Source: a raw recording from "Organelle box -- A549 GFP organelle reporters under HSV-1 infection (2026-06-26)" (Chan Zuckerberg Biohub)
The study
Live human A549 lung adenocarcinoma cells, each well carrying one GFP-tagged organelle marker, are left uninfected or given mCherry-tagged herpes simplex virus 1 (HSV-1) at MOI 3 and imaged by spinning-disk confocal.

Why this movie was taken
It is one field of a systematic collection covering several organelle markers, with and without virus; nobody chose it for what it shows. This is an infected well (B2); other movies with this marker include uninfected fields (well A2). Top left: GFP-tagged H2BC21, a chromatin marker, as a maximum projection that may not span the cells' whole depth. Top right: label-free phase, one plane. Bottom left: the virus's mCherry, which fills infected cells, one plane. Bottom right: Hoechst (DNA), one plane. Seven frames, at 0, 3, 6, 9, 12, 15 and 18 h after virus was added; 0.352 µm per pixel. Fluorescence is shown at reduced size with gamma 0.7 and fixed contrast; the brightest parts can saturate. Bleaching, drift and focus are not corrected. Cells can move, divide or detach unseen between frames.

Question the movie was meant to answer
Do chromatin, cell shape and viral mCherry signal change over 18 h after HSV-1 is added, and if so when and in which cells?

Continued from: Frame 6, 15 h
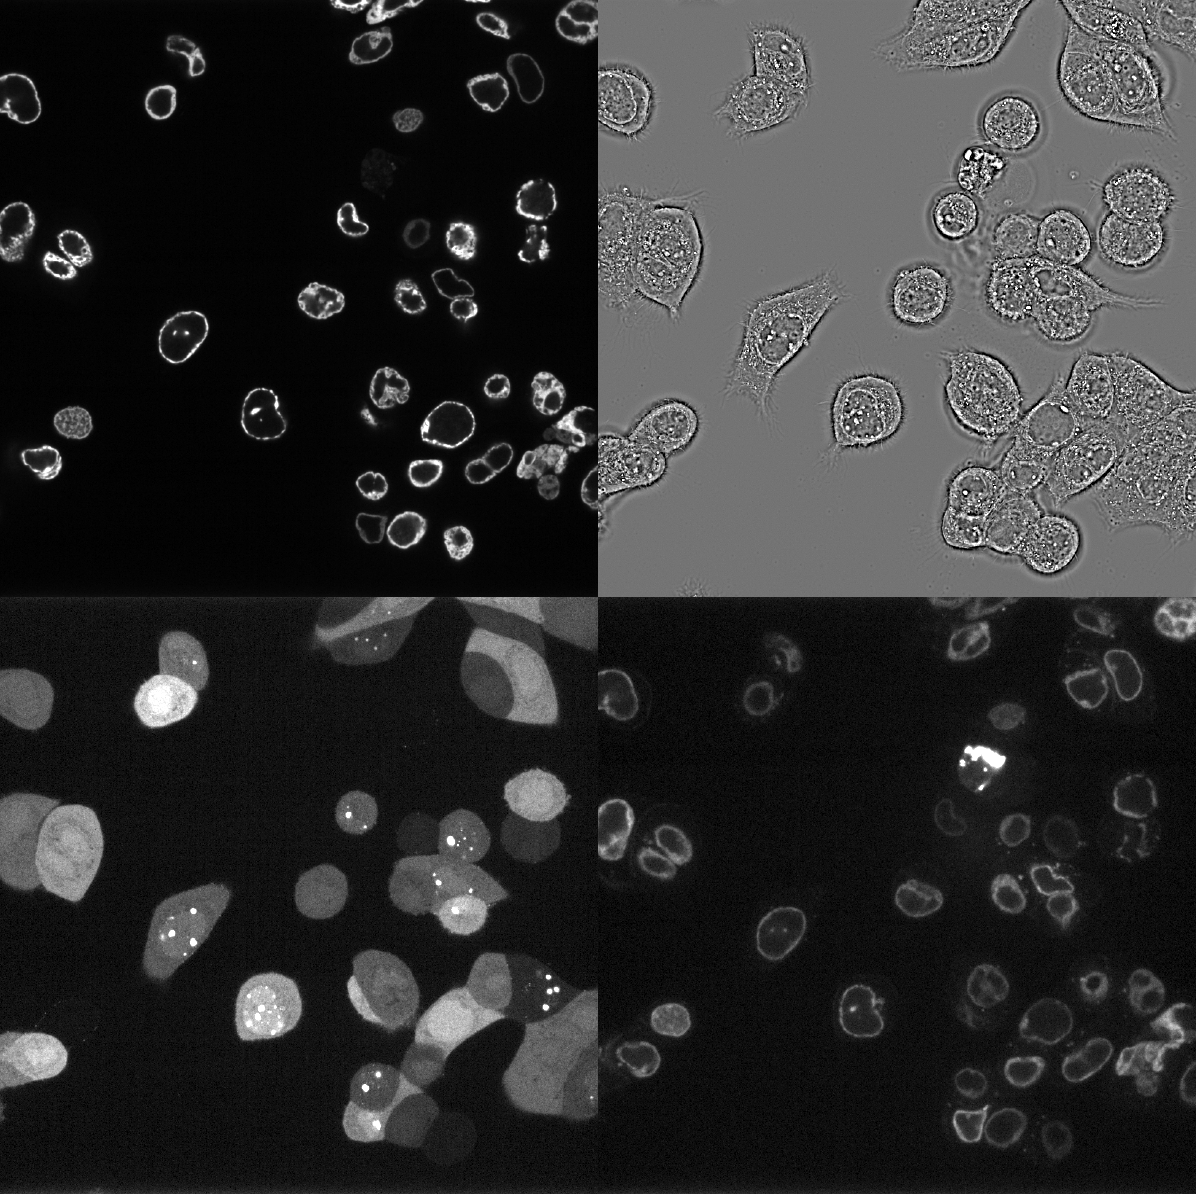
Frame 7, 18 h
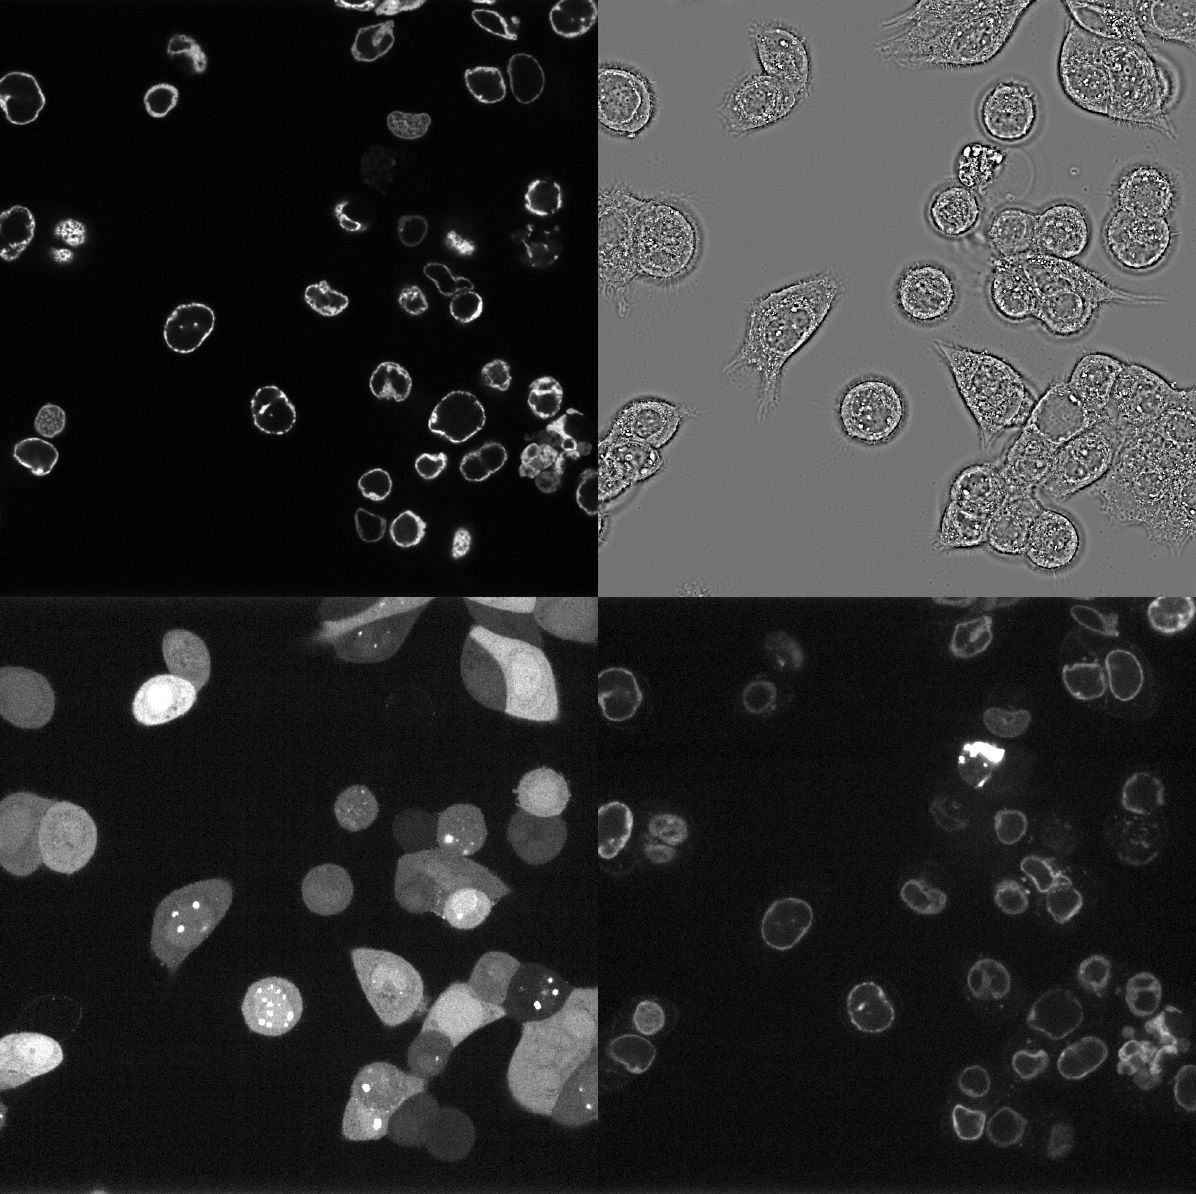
HSV-1-infected nuclei are entering a late phase in which some marginal chromatin collapses into clumps. The left binucleate-looking cell had two H2B rims at 15 h; it has rounded and now holds two smaller, H2B-bright masses, and the bottom-tip nucleus compacts similarly as its mCherry becomes clearly detectable. Rounding can tilt nuclei or move them partly out of the imaged depth, so true condensation is probable rather than proven. In the right-hand pair, the clumped nucleus has dispersed into dim fragments, strengthening early death, yet the cell stays intact with brighter mCherry.

The crescent-shaped cell is gone as a separate cell, with no second nucleus visible, while its neighbour's mCherry has about doubled. It may have died and detached, slipped out of the plane or merged. In the lower cluster, a dim and a bright neighbour with a sharp boundary at 15 h now share similar mCherry around two nuclei. Fusion could mix their contents, but the bright cell did not dim and other infected cells brightened comparably, so new expression fits as well.

mCherry spots have faded or become finer in some cells, although focus may contribute. The bent hollow nucleus still lacks clear mCherry. Both filled nuclei also lack cytoplasmic mCherry; faint specks outlining those cells could be bound virus or debris.

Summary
HSV-1 replicates in the host nucleus. Growing replication compartments are known to push histone-bound DNA toward the nuclear edge (PMC6832731), and here that remodelling unfolded cell by cell. At 0 h the A549 cells were mostly well spread, with filled interphase nuclei and no detectable mCherry. By 3 h one cell was faintly mCherry-positive and its nucleus was hollow, while several island cells had rounded. By 6 h several more cells were positive, and H2B and Hoechst lined cavities in their nuclei. By 9 h 20 or more cells were positive, about half the clearly outlined nuclei were hollow, and separate holes had often become one cavity, as expected if compartments merge. By 12 h infection had reached most of the field, though a few nuclei started late. At 15–18 h some marginal chromatin broke up or compacted and one bright crescent-shaped cell was lost from view, while most infected cells stayed attached. Two cells kept filled nuclei and no clear cytoplasmic mCherry to the end. The irregular, Hoechst-bright nucleus was present at 0 h, so that death cannot be attributed to infection.

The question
Yes for chromatin and mCherry, partly for shape. mCherry appears from 3 h, covers about 9% of the field at 6 h, 25% at 9 h and 32% at 12 h, then mainly brightens in cells already positive. The share of clearly outlined nuclei that are hollow goes from none at 0–3 h to 17% at 6 h, 56% at 9 h and 83% at 15 h; in three uninfected fields it never exceeds about 12%, and mCherry stays absent. Two other infected fields, one from another well, hollow out on a similar schedule. Chromatin loss from the nuclear interior therefore follows infection, not time in culture. Most hollow nuclei lie in mCherry-positive cells, with one clear exception below. Uninfected cells stay spread, keep dividing and fill gaps, and their round cells are mostly mitotic, so handling does not explain the rounding from 3 h. Shape is still a poor guide to single cells: both isolated central cells rounded by 6 h, respread by 9 h while infected, and one was round again at 18 h. The 3 h spacing blurs onset times, no marker identifies replication compartments, and single planes can miss weak signal.

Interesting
1. Chromatin displacement and the reporter can separate. A right-edge nucleus was hollow at 6 h with barely detectable mCherry and its cell clearly positive at 9 h. One bent nucleus at the sheet's right side stayed hollow from 9 to 18 h in an intact cell with no clear mCherry. The reporter may lag or be missing in some infections, or that nucleus may be hollow for another reason. The observation is clear, the cause is not; test with ICP8 or viral-DNA labelling, faster imaging and a replication inhibitor such as acyclovir.

2. Several packed nuclear lobes of unequal H2B share one even mCherry area at the right edge from 12 h; a crescent-shaped cell disappeared against its neighbour between 15 and 18 h; and two lower-cluster neighbours came to share similar mCherry, though the bright one did not dim. This could be cell fusion, but lobed nuclei, overlap, death or new expression would look alike. Low confidence; test with a membrane marker, mixed differently labelled cells and fusion-blocking gB or gH antibodies.

3. Bright mCherry spots form inside or against the rim of some hollow nuclei, even in a dim cell at 15–18 h, so total mCherry alone does not predict them. They could be viral assemblies or reporter aggregates; some fluorescent tags on the capsid protein VP26 make nuclear aggregates that often lack capsids (PMC3432071), though this virus's tag is not stated. The spots are clear, their identity is not; test with capsid staining, z-stacks and untagged virus in cells expressing mCherry.

